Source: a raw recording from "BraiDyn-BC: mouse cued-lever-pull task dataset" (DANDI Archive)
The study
25 water-restricted, head-fixed mice learned over 15 sessions to pull a lever with the right forelimb within 1 s of a tone and hold it for water. The collection relates cortex-wide activity to movement and learning.

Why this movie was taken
It is one of many recordings, not chosen for its content: training day 12, awake male VGluT1-Cre::Ai162 mouse, 124 days old. GCaMP6s in excitatory neurons reports population calcium, not single cells. Dorsal cortex is seen through intact skull: olfactory bulbs top, visual cortex bottom, left hemisphere left. Left panel: blue-excited fluorescence, fixed contrast. Right: blue minus violet dF/F (brighter = more active), relative to each pixel's 25th percentile in this clip, -3.0% to +14.5%; some blood-flow signal remains on vessels. Excerpt of 59.4 s, 199 frames, about 0.3 s each (9 raw frames averaged); no spatial scale. Tones with successful pulls: 3.9, 28.8 s; water: 4.1, 29.1 s. Longer lever pulls: 4.0-6.6, 12.9-14.6, 29.0-32.6, 36.4-37.4, 38.4-40.1, 44.2-45.7 s; brief ones in between and later. Licks: 4.1-5.9, 13.1-13.4, 29.1-30.1, 36.5-37.1, 39.0, 44.5 s.

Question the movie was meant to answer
Does activity across dorsal cortex change around tones, pulls, licking and water, and if so where and when, and does it differ between cued and uncued pulls?

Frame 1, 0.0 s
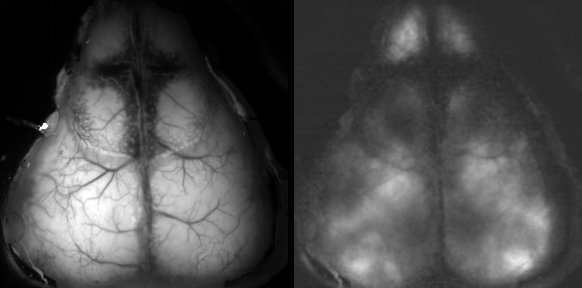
The mouse's dorsal cortex works here as a set of linked maps: frontal motor areas shape limb and tongue movements, parietal somatosensory areas receive touch and body-position signals through the thalamus, and visual cortex lies at the back, with the olfactory bulbs in front. Excitatory neurons carry most of the long-range traffic, including callosal links between hemispheres. When they fire, calcium enters and GCaMP6s brightens, then fades over roughly a second, so each pixel sums many cell bodies, dendrites and axons over the recent past. By day 12 this mouse has had long practice linking tone, right-forelimb pull and water; the left motor and forelimb somatosensory cortex, opposite the working limb, are the natural places to look for a pull signal.

The cortex is already active, nearly 4 s before the first tone and with no listed pull or lick. Both olfactory bulbs, a medial central patch probably including limb and trunk somatosensory cortex, and posterolateral cortex reaching visual areas are raised above their low-activity baseline, while most frontal motor cortex stays near it. The rough left-right symmetry suits shared thalamic, callosal or arousal drive. Sniffing could explain the bulbs, though breathing is not measured. The load sensor reads low as the clip opens, about a fifth of its session average, so if body movement drove the central patches it had probably already ended.

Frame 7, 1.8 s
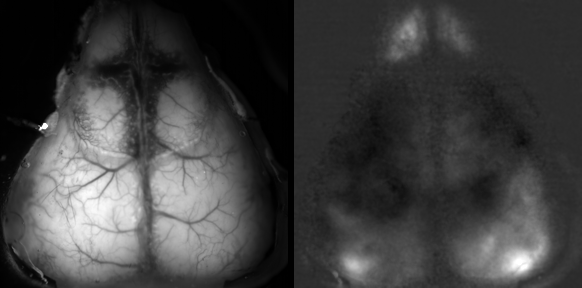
The somatosensory and motor cortex falls quiet about 2 s before the first tone, while the visual end of the cortex stays active. Population calcium in the limb and trunk patches drops mostly within the first second, about as fast as GCaMP6s fades, so firing there probably fell sharply at or before the start of the clip. The load sensor shows the mouse nearly still, so the fading signal is probably the tail of something that happened earlier. By 1.8 s matching parietal patches on both sides, and left frontolateral cortex, lie at or below their low-activity baseline. Reduced excitatory drive would explain this, though leftover blood-volume signal could deepen the dip.

Posterolateral cortex, probably including lateral visual areas, holds its signal and grows stronger on the right by 0.9 s, so its neurons must still be firing. The bulbs also stay raised until 1.5 s, then lose nearly half their signal by 1.8 s. This split weakens the earlier idea of one shared arousal drive; separate sensory or thalamic inputs fit better. A quiet motor map could reflect waiting for the cue, but the mouse's posture is not visible.

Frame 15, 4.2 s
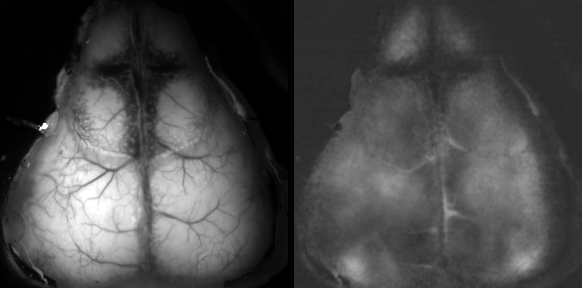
The cortex switches from quiet to broad, two-sided activation as the mouse hears the tone, pulls and begins licking for water. Until 3.3 s the quieting deepens: matching parietal patches stay below baseline, the bulbs fade nearly to baseline and right posterior cortex loses most of its signal. Right lateral somatosensory cortex, probably whisker cortex, is the exception and stays moderately active throughout, so one part of the body map was engaged while its neighbours were silent.

The parietal patches start to climb back in the 0.3 s just before the tone and are clearly rising at 3.9 s; at 4.2 s frontal motor areas join, with the left parietal patch, perhaps limb cortex, especially bright. Touch and body-position input from the limb and mouth, motor commands and a surge of arousal could all contribute; events 0.1 s apart cannot be separated with 0.3 s averaging and slow GCaMP6s. The strong right-sided rise argues against a purely contralateral forelimb signal. Returning bulb activity would fit sniffing. Vessels and tissue edges light up abruptly, probably from movement, so some of the diffuse rise may not be neuronal.

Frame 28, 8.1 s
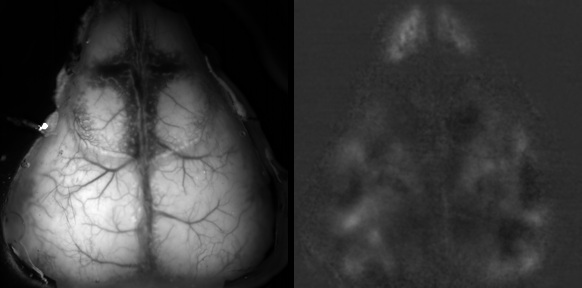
The mouse's limb somatosensory cortex stays strongly active through the hold and drinking, then shuts down after lever release. By 4.8 s the diffuse rise has resolved into discrete, mirrored parietal patches with weaker lateral frontal motor activity. Such regional structure makes a mostly neuronal signal more convincing. The left patch is brightest at 6.0 s, giving a modest bias opposite the working forelimb, but the strong right patch suggests bilateral posture, bracing or callosal drive. The patches lie medial to small separate foci that may mark forelimb cortex, so hindlimb and trunk posture could contribute much of their signal.

The bulbs fall as licking proceeds, the left below baseline from 4.8 s and lowest at 5.1-5.4 s, and climb back as licking ends. Drinking may have changed breathing and reduced odour-driven input, though a blood or movement effect could contribute.

An oblique band along left posterior somatosensory cortex, perhaps trunk or whisker areas, is already forming before release at 6.6 s and peaks near 7.2 s, just after a brief pull at 7.0 s, so it reflects ongoing movement or posture more than letting go. Frontal cortex and the parietal patches then fade almost together, the patches mainly between 7.2 and 8.1 s, leaving small posterolateral foci. Slow calcium decay explains part of this lag.

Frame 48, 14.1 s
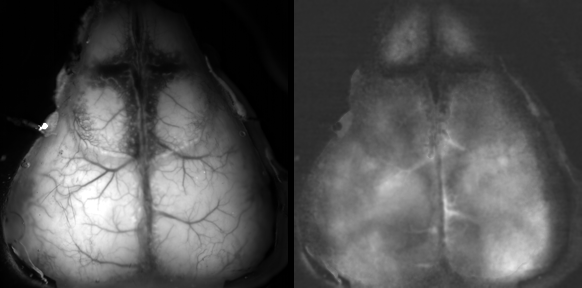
The mouse's cortex activates broadly on both sides for an uncued pull, so neither tone nor water is needed for this response. The parietal shutdown was brief: both patches and small medial frontal areas are active again at 9.0 s with a brief lever pull at 8.9 s. Activity then narrows to a left focus, probably limb or trunk somatosensory cortex, which persists at 11.1 and 12.0 s while posterolateral cortex, especially right, drops well below baseline. No pull is recorded then and the load sensor is at its quietest, so this focus, opposite the working forelimb, could reflect steady lever contact, a held posture or preparation rather than pulling.

At 13.2 s, just after pull onset and during licking, lateral frontal and parietal cortex are active on both sides, as in the cued trial, but visual areas remain low. By 14.1 s, with licking over but the lever still held, posterior cortex has risen strongly, most on the right. This later wave suggests visual input or arousal joining movement signals. Bright midline vessels mean a movement-linked change in blood may inflate it.

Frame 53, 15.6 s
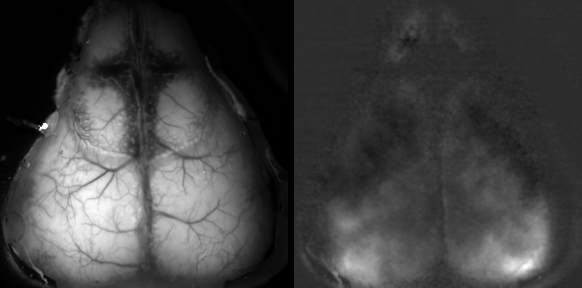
The mouse's cortex shuts down from front to back around the lever release at 14.6 s, leaving visual areas as the main active region. Frontal motor cortex is already fading during the last of the hold, and by 15.6 s it and the adjoining anterolateral somatosensory cortex lie at or below baseline on both sides. The mirrored parietal patches outlast release, then fade mostly between 15.0 and 15.6 s. Frontal cortex leads the parietal patches by about half a second or more here, a clearer order than after the rewarded pull, when both faded nearly together; the sequence therefore need not involve reward, with slow calcium decay adding to the lag.

Posterolateral cortex instead strengthens until about 15.0 s, right side first and left catching up, then dims only partly. The midline vessel brightness was largely gone within 0.3 s while this signal grew, so the posterior signal is probably neuronal; the vessel flash looks like a brief movement-linked change in the large veins. Visual input or lingering arousal could sustain posterior firing. The bulbs brighten around release, then collapse by 15.6 s, perhaps a short sniffing bout.

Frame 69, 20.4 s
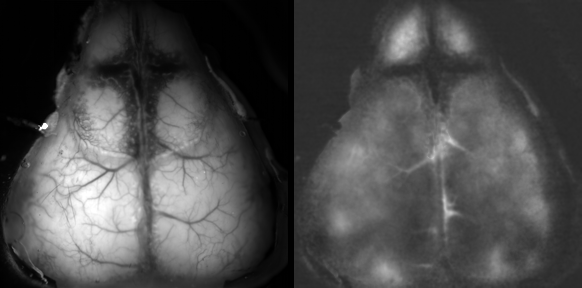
The mouse's cortex passes through a deep lull, then reactivates on both sides around two brief uncued lever pulls, at 18.8 s and 20.2-20.6 s, with no tone or lick. By 16.5 s the posterior signal has shrunk to a rim around a quieter centre, clearest on the right, perhaps higher visual areas outlasting a neighbour. The matching parietal patches and both bulbs then sink below baseline, the patches lowest near 17.1 s; the load sensor is near its minimum, so limb-related input has probably stopped.

Lateral somatosensory cortex, probably whisker or face areas, recovers first, on the left by 18.0 s and on both sides by 18.6 s, before the first brief pull. The bulbs are active by 19.5 s and strong by 20.4 s, when frontal cortex joins during the second pull but medial parietal cortex stays comparatively weak. A whisking and sniffing bout, which rodents often couple, could lead into the pulls, though neither is measured. Midline vessels and tissue edges brighten too, so movement or blood flow probably inflates the final diffuse rise, but not the earlier lateral onset.

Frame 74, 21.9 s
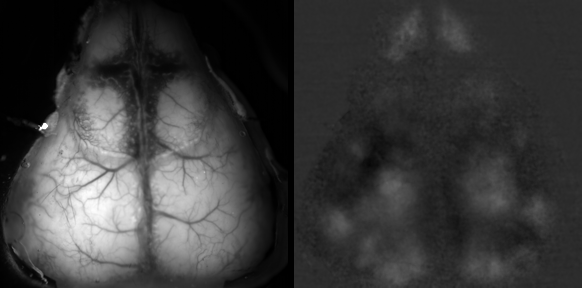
The mouse's cortex passes the bout from lateral and frontal areas to limb somatosensory cortex, then quiets from front to back after the brief lever pull ends at 20.6 s. Frontal and lateral activity holds at 20.7 s although the bright midline vessels have already turned dark, so the vessel flash was probably a brief movement effect while much of the diffuse rise was neuronal.

The medial parietal patches, weak at 20.4 s, stand out on both sides by 21.0 s, with a small bright focus on the left. Limb and trunk cortex thus peaks after this short pull rather than during it, as slow GCaMP6s and returning touch and body-position input would allow.

Frontal cortex is near baseline by 21.6 s, and by 21.9 s left anterolateral somatosensory cortex has dropped below it. Parietal patches, posterolateral foci and visual areas fade more slowly, perhaps through continuing sensory input as well as calcium decay. The same order after a short pull without licking suggests a general end-of-movement pattern. The bulbs dim but remain active, consistent with sniffing.

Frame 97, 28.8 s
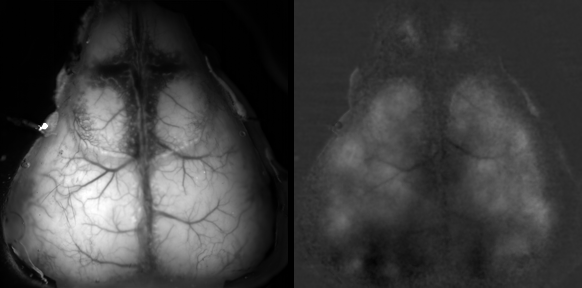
The mouse's cortex idles through about 6 s of weak, shifting activity, then activates broadly on both sides from 27.9 s, nearly a second before the second tone. A brief pull at 24.4 s is followed by only a small rise in frontal and limb cortex at 24.6 s; parietal and posterolateral patches otherwise come and go, as at 25.2 s, without building into a bout. The bulbs fall well below baseline by 25.8 s, perhaps with slower breathing. By 27.6 s most posterior cortex is low, apart from a right posterolateral focus.

At 27.9 s frontal motor, lateral somatosensory and parietal cortex step up together and then hold this level, so the tone cannot have caused it; anticipation, motor preparation or small movements are possible. At 28.8 s, in the frame that contains the tone, the same areas gain only a little more, while most visual cortex stays low, as early in the uncued pull. The listed long pull starts at 29.0 s and licking at 29.1 s, so most of this rise precedes both. Bright tissue edges suggest some motion, but the strong regional pattern is probably mainly neuronal.

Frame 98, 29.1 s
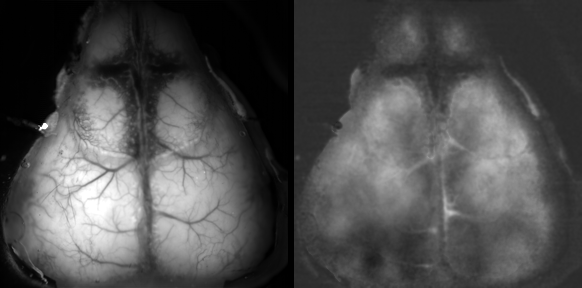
The mouse's cortex escalates its two-sided activation as the pull and licking begin, a stronger version of the first cued trial's response. Excitatory neurons in lateral frontal motor, lateral somatosensory and parietal limb cortex all gain signal within 0.3 s, more than doubling in areas already raised since 27.9 s, so movement commands and new touch and body-position input probably add to activity that began before the tone. The right hemisphere responds at least as strongly as the left, again arguing against a signal confined to the hemisphere opposite the working forelimb. Tongue, face and posture, which engage both sides, are likely contributors.

The response is not uniform: cortex beside the midline, probably including retrosplenial areas, and left visual cortex stay comparatively low. Both bulbs brighten sharply, consistent with a sniff at cue or water. The midline sinus and its draining veins switch from dark to bright, faster than a typical blood-flow response to neural activity, so movement, perhaps by displacing blood from the veins, probably inflates some of the diffuse rise.

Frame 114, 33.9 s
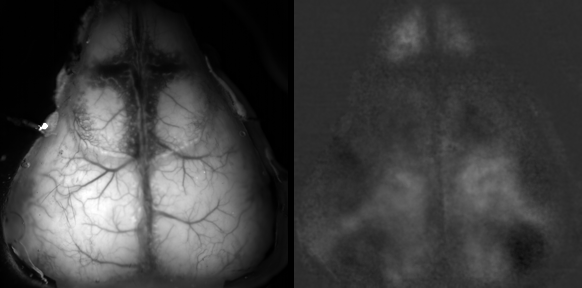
The mouse's limb somatosensory cortex carries the hold again, then collapses after release, much as in the first cued trial. By 30.0 s the diffuse rise has sharpened into mirrored parietal patches, with lateral frontal motor cortex active. The left patch peaks at 30.9 s, about a third stronger than the right, fitting two-sided bracing with some added input from the working forelimb.

Both bulbs plunge below baseline during licking, left more deeply, then are back above it by 30.6 s, just after the last lick, and are bright at 32.4 s. This repeat strengthens the link to drinking, probably through altered breathing, followed by renewed sniffing.

An oblique band along posterior somatosensory cortex, perhaps whisker or trunk areas, appears by 31.5 s, mainly left, then on both sides before release at 32.6 s. As in the first hold it precedes letting go; resumed whisking or a change of posture is possible.

Frontal cortex fades first, about half a second ahead of the parietal patches, which drop mostly between 33.0 and 33.9 s. Right posterolateral cortex falls below baseline, unlike the lingering visual signal after the uncued pull.

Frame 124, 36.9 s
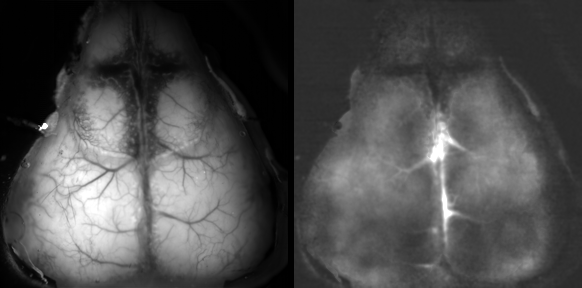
The mouse's cortex quiets after the rewarded hold, then builds from lateral somatosensory foci into a broad two-sided response to an uncued pull. The left parietal patch fades by 34.5 s, while the right lingers faintly. By 35.4 s paired lateral foci, probably whisker or face cortex, appear, left stronger. They strengthen by 36.0 s with weak frontal activity, before the listed pull at 36.4 s and licking at 36.5 s. The same areas led the bout near 18 s. No brief pull is recorded here and the load sensor was near its minimum when the foci appeared, so whisking or small orofacial movement, or preparation, is more likely to precede the main action.

At 36.9 s frontal and somatosensory cortex are broadly raised, while central visual areas stay comparatively low, as early in other pulls. The exceptionally bright midline vessels suggest movement, perhaps with blood flow, inflates this rise.

The bulbs sink well below baseline at 36.0 s without listed licking, then recover during it; this weakens my link between bulb suppression and drinking.

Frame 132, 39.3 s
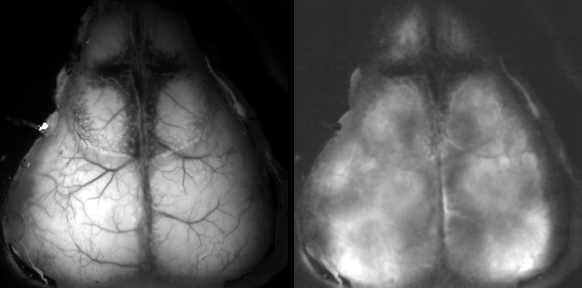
The mouse's cortex ends one uncued pull by quieting from the frontal midline outward, then reactivates far more strongly for the next. Around release at 37.4 s medial frontal cortex dims first, while lateral frontal and parietal areas fall together over the next half second. Mirrored parietal patches, probably limb cortex, linger as a round right patch and small left foci until 38.4 s, as slow calcium decay or continuing limb input would allow. Both bulbs instead become bright by 37.8 s, after the last lick, consistent with renewed sniffing.

By 39.0 s, 0.6 s into the new pull, frontal and parietal cortex are active on both sides, but posterolateral cortex, probably including lateral visual areas, is strongest and grows further by 39.3 s. Midline vessels are bright at 39.0 s but dim as this signal grows, so the posterior rise is probably mainly neuronal. A strong posterior wave also came with the 12.9 s uncued pull; the shorter pull just ended lacked it, and both cued pulls raised posterior cortex mainly on the right and less strongly. Visual input or arousal could drive it; a link to missing reward would be a guess. The bulbs stay active around the 39.0 s lick, further weakening the drinking link.

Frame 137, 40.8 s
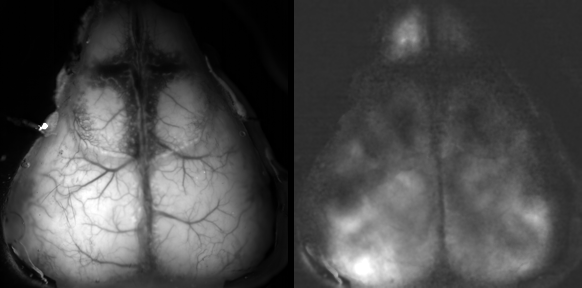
The mouse's cortex quiets from front to back as this uncued pull ends, while posterior areas keep much of their signal. Left lateral somatosensory cortex and lateral frontal motor cortex weaken first, during the hold, and frontal signal has halved by about release (40.1 s); the parietal patches reach that point about half a second later. By 39.9 s an oblique band joins the left parietal patch to posterolateral cortex, again before release, supporting a whisker, trunk or postural contribution rather than a response to letting go. The right parietal patch fades more than the left, leaving a modest bias opposite the working forelimb.

Posterior visual cortex stays brightest on the left, with a right lateral rim. As after the 12.9 s uncued pull, this outlasts the pull, so continuing visual input or arousal is plausible besides slow calcium decay. The load sensor is still above average around this time, so body movement may continue too. Midline vessels lose their brightness by 40.5 s, while these regional patterns remain, supporting a neuronal source.

The left bulb stays strong as the right fades. Sniffing alone would not readily explain this split; unequal nostril airflow is one possibility.

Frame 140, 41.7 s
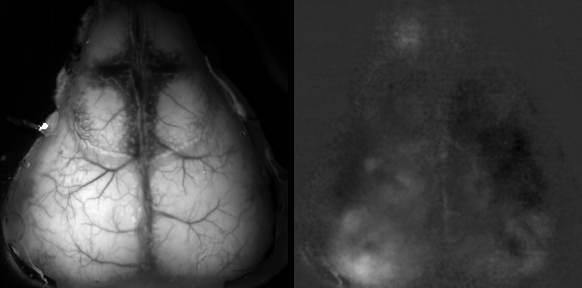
The mouse's cortex goes on shutting down after release, and the two hemispheres now quiet unevenly. Left lateral somatosensory cortex is below baseline by 41.1 s. Right frontal and lateral somatosensory cortex follow, deepening through 41.7 s to become the lowest areas, so excitatory firing there has probably dropped under its usual idle level, perhaps with a leftover blood-volume contribution.

The left hemisphere keeps weak parietal foci, probably limb cortex, while the right parietal patch nearly disappears. Continuing input from the right forelimb could explain this, but left posterior visual cortex also outlasts its right counterpart, where only a faint rim surrounds a quiet centre. The bias is therefore not specific to the limb map.

Most areas fade smoothly over about 0.9 s, which calcium decay alone could produce; the stronger left visual signal also dims, so it need not mean renewed firing. The left bulb fades mainly after 41.1 s, narrowing the earlier difference between the bulbs.

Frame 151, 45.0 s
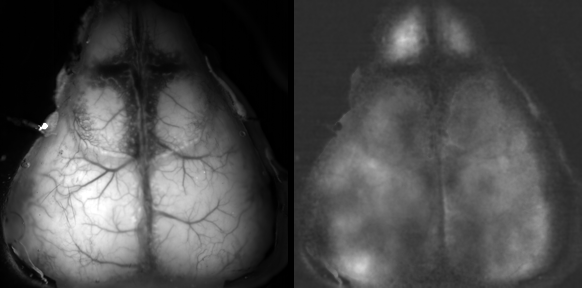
The mouse's cortex sinks into a somatosensory lull while visual areas fire in a brief two-sided burst, then activates on both sides for another uncued pull. At 42.6 s posterior visual cortex brightens abruptly on both sides, most on the right, with no listed pull or lick and the load sensor near its minimum, so calcium decay or limb movement cannot explain it; a visual event or an internal change of state could. Within 0.3-0.6 s the centres hollow out and only rings remain, probably the areas bordering primary visual cortex, while both parietal patches sink below baseline, right deeper. Cortex beside the midline, probably cingulate and retrosplenial, rises weakly by 43.5 s. The left-sided visual bias was therefore temporary.

Both bulbs brighten by 43.8 s, before the listed pull at 44.2 s, consistent with sniffing, while frontal cortex is still low. Unlike before the 36.4 s pull, no broad cortical build-up is evident.

Frontal and somatosensory areas rise by 44.4 s, while a right visual focus stays suppressed until it joins by 45.0 s. This delayed posterior rise resembles the 12.9 s pull. Midline vessels flash, then dim as cortical signal grows, supporting a mainly neuronal later rise. The bulbs stay bright after the 44.5 s lick, so licking does not reliably suppress them.

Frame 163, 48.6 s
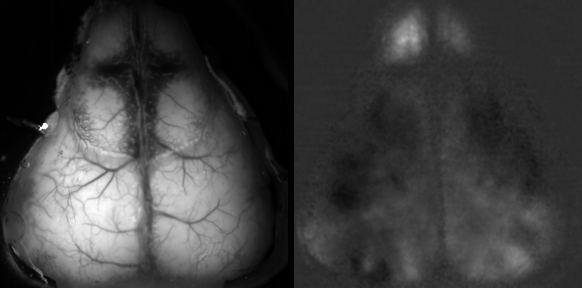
The mouse's cortex quiets from front to back around release (45.7 s), but limb somatosensory cortex then re-engages with two brief pulls, at 46.5 s and 46.9-47.4 s, before a general shutdown. Frontal motor areas are already dimming at 45.6 s, and left lateral somatosensory cortex falls to or below baseline by 46.8 s. Vessels turn dark at 45.6-46.2 s, so blood flow or movement may distort the early fade.

Both parietal patches dip by 46.2-46.5 s and strengthen again by 47.1-47.4 s, the left more than doubling, with the oblique band to posterolateral cortex standing out again. Calcium decay from the earlier pull cannot explain this gain; body-position and touch input from the brief pulls, with posture or whisking, is the likely source. Lateral frontal cortex stays near baseline meanwhile, but a medial frontal strip peaks at 47.1 s and lasts until about 48.0 s. By 48.6 s mainly right posterior foci remain, perhaps higher visual areas.

The bulbs peak near 46.2 s, consistent with sniffing, then fade, the right further. Because the left again exceeds the right, a lasting difference in expression or optics may explain my earlier bulb asymmetry better than nostril airflow.

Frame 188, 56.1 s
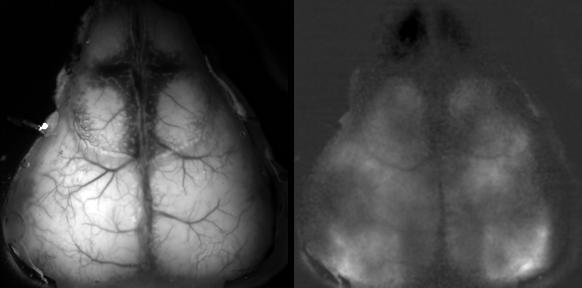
The mouse's cortex runs two distinct activations around brief uncued pulls, without licking, first somatosensory, then mainly visual. After a lull deepest near 51.0 s, lateral somatosensory cortex rises on both sides from 51.9 s, with a brief pull at 51.8 s. It strengthens with frontal cortex by 53.7 s, during and after another pull at 53.3-53.6 s, while areas beside the midline stay low; limb input, with whisking or face movement, fits this pattern. Narrow posterior streaks join, perhaps part of the visual areas. Most of this activity is gone by 54.9 s.

Visual cortex then rises on its own from 55.2 s, about half a second before a brief pull at 55.7 s, with a straight medial border suggesting primary visual cortex. Frontal and parietal areas join only at 55.8 s, so visual input or arousal came before the limb movement. By 56.1 s visual cortex is strongest on both sides. The midline vessels stay dark, favouring a mainly neuronal source, though movement may exaggerate the brightest outer edges.

The bulbs hold until about 50 s, recover only weakly in the first activation and sink well below baseline in the second, so cortical activation need not mean sniffing. The left bulb swings further in both directions, supporting an expression or optical difference.

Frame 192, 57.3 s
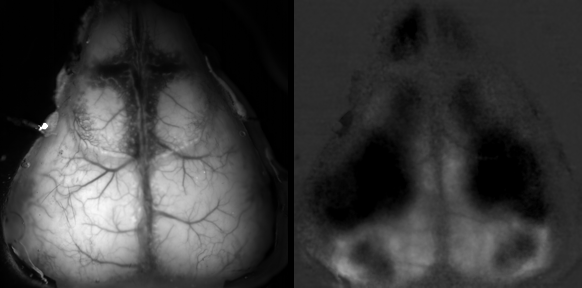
The mouse's cortex flips from broad activation to a two-sided opposition, with somatosensory areas silenced while visual and midline areas gain signal. At 56.4 s visual cortex dips as the mirrored parietal patches hold. Visual cortex rebounds at 56.7 s, leaving only a left parietal focus, and by 57.3 s whisker and limb cortex are deeply below baseline and frontal cortex more mildly so. The somatosensory drop is also present in the uncorrected fluorescence, so blood correction does not create it.

Retrosplenial and probably cingulate neurons beside the midline rise from 57.0 s. Calcium decay cannot produce that gain, and the sinus stays darker than its surroundings, favouring firing over a vessel artefact. The sequence, a visual burst, then hollowed rings, then midline activity over a silent body map, repeats the weaker episode at 42.6-43.5 s. In another mouse of this dataset, anaesthetised, a light flash drives visual cortex and then a similar midline band, so visual drive spreading to midline cortex is one explanation. A pause in movement is another, but the two-second load averages cannot show one here; withdrawn thalamic drive or local inhibition could silence the body map.

Visual cortex turns from filled patches to rings within 0.6 s. The hollow opens inside probable primary visual cortex, so the ring probably combines its margin with the visual areas that border it (PMC5218535). The bulbs stay low, suggesting little sniffing.

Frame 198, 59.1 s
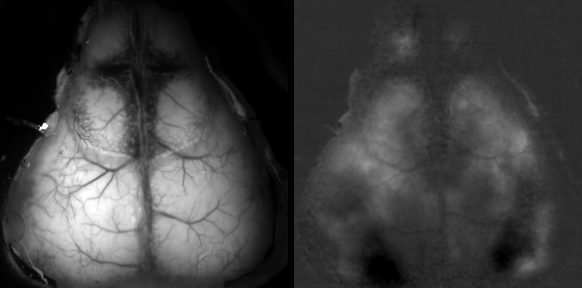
The mouse's cortex leaves the midline-versus-somatosensory opposition and re-engages from front to back, while part of visual cortex stays silent. Retrosplenial and probable cingulate activity stays high until 58.2 s and is mostly gone by 58.8 s, a fade that calcium decay alone could explain. Somatosensory cortex stays suppressed until 57.9 s; its medial limb areas then return close to baseline within 0.3 s, left more fully than right, suggesting renewed thalamic drive or release from inhibition. A lateral zone, probably whisker cortex, recovers later, left before right.

From 58.5 s frontal motor and anterolateral somatosensory neurons rise on both sides, and the bulbs become active by 59.1 s. With brighter tissue edges, this fits orofacial or limb movement with sniffing. No lick or pull is listed yet, so the rise may include preparation; it fits an end to a pause, but does not prove that there was one.

The hollows in probable primary visual cortex sink well below baseline from 57.9 s, and they do so in the uncorrected fluorescence too, so they reflect local suppression or lost input, not merely weaker firing inside an active ring.

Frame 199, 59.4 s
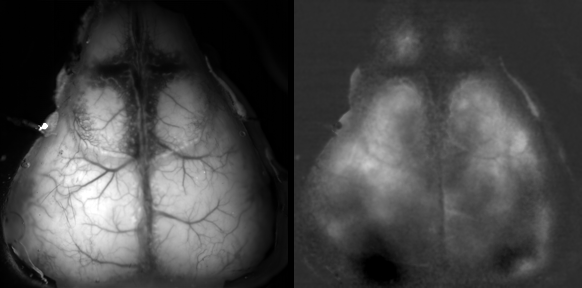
The mouse's cortex builds the activation that began at 58.5 s into a broad, two-sided state as a lever pull begins at 59.4 s. Excitatory neurons in frontal motor and lateral somatosensory cortex gain signal on both sides within 0.3 s. The left focus, probably whisker or forelimb cortex, spreads medially toward the parietal limb areas, while cortex beside the midline stays comparatively low. The rise started almost a second before the pull, much as at 27.9 s, so preparation or smaller movements probably came first. The bulbs brighten further, left more than right, consistent with sniffing. Vessels near the sinus brighten again, as in other movements, so movement-linked changes in the veins may inflate part of the rise.

Visual suppression now lifts unevenly: the right hollow partly refills while the left stays deeply below baseline, so lost input or local inhibition is probably ending at different times in the two hemispheres.

Across the clip, frontal and limb cortex follow the load sensor closely and visual cortex only loosely. The broad response therefore belongs to movement or arousal generally, and two cued trials are too few to establish a cue-specific difference.

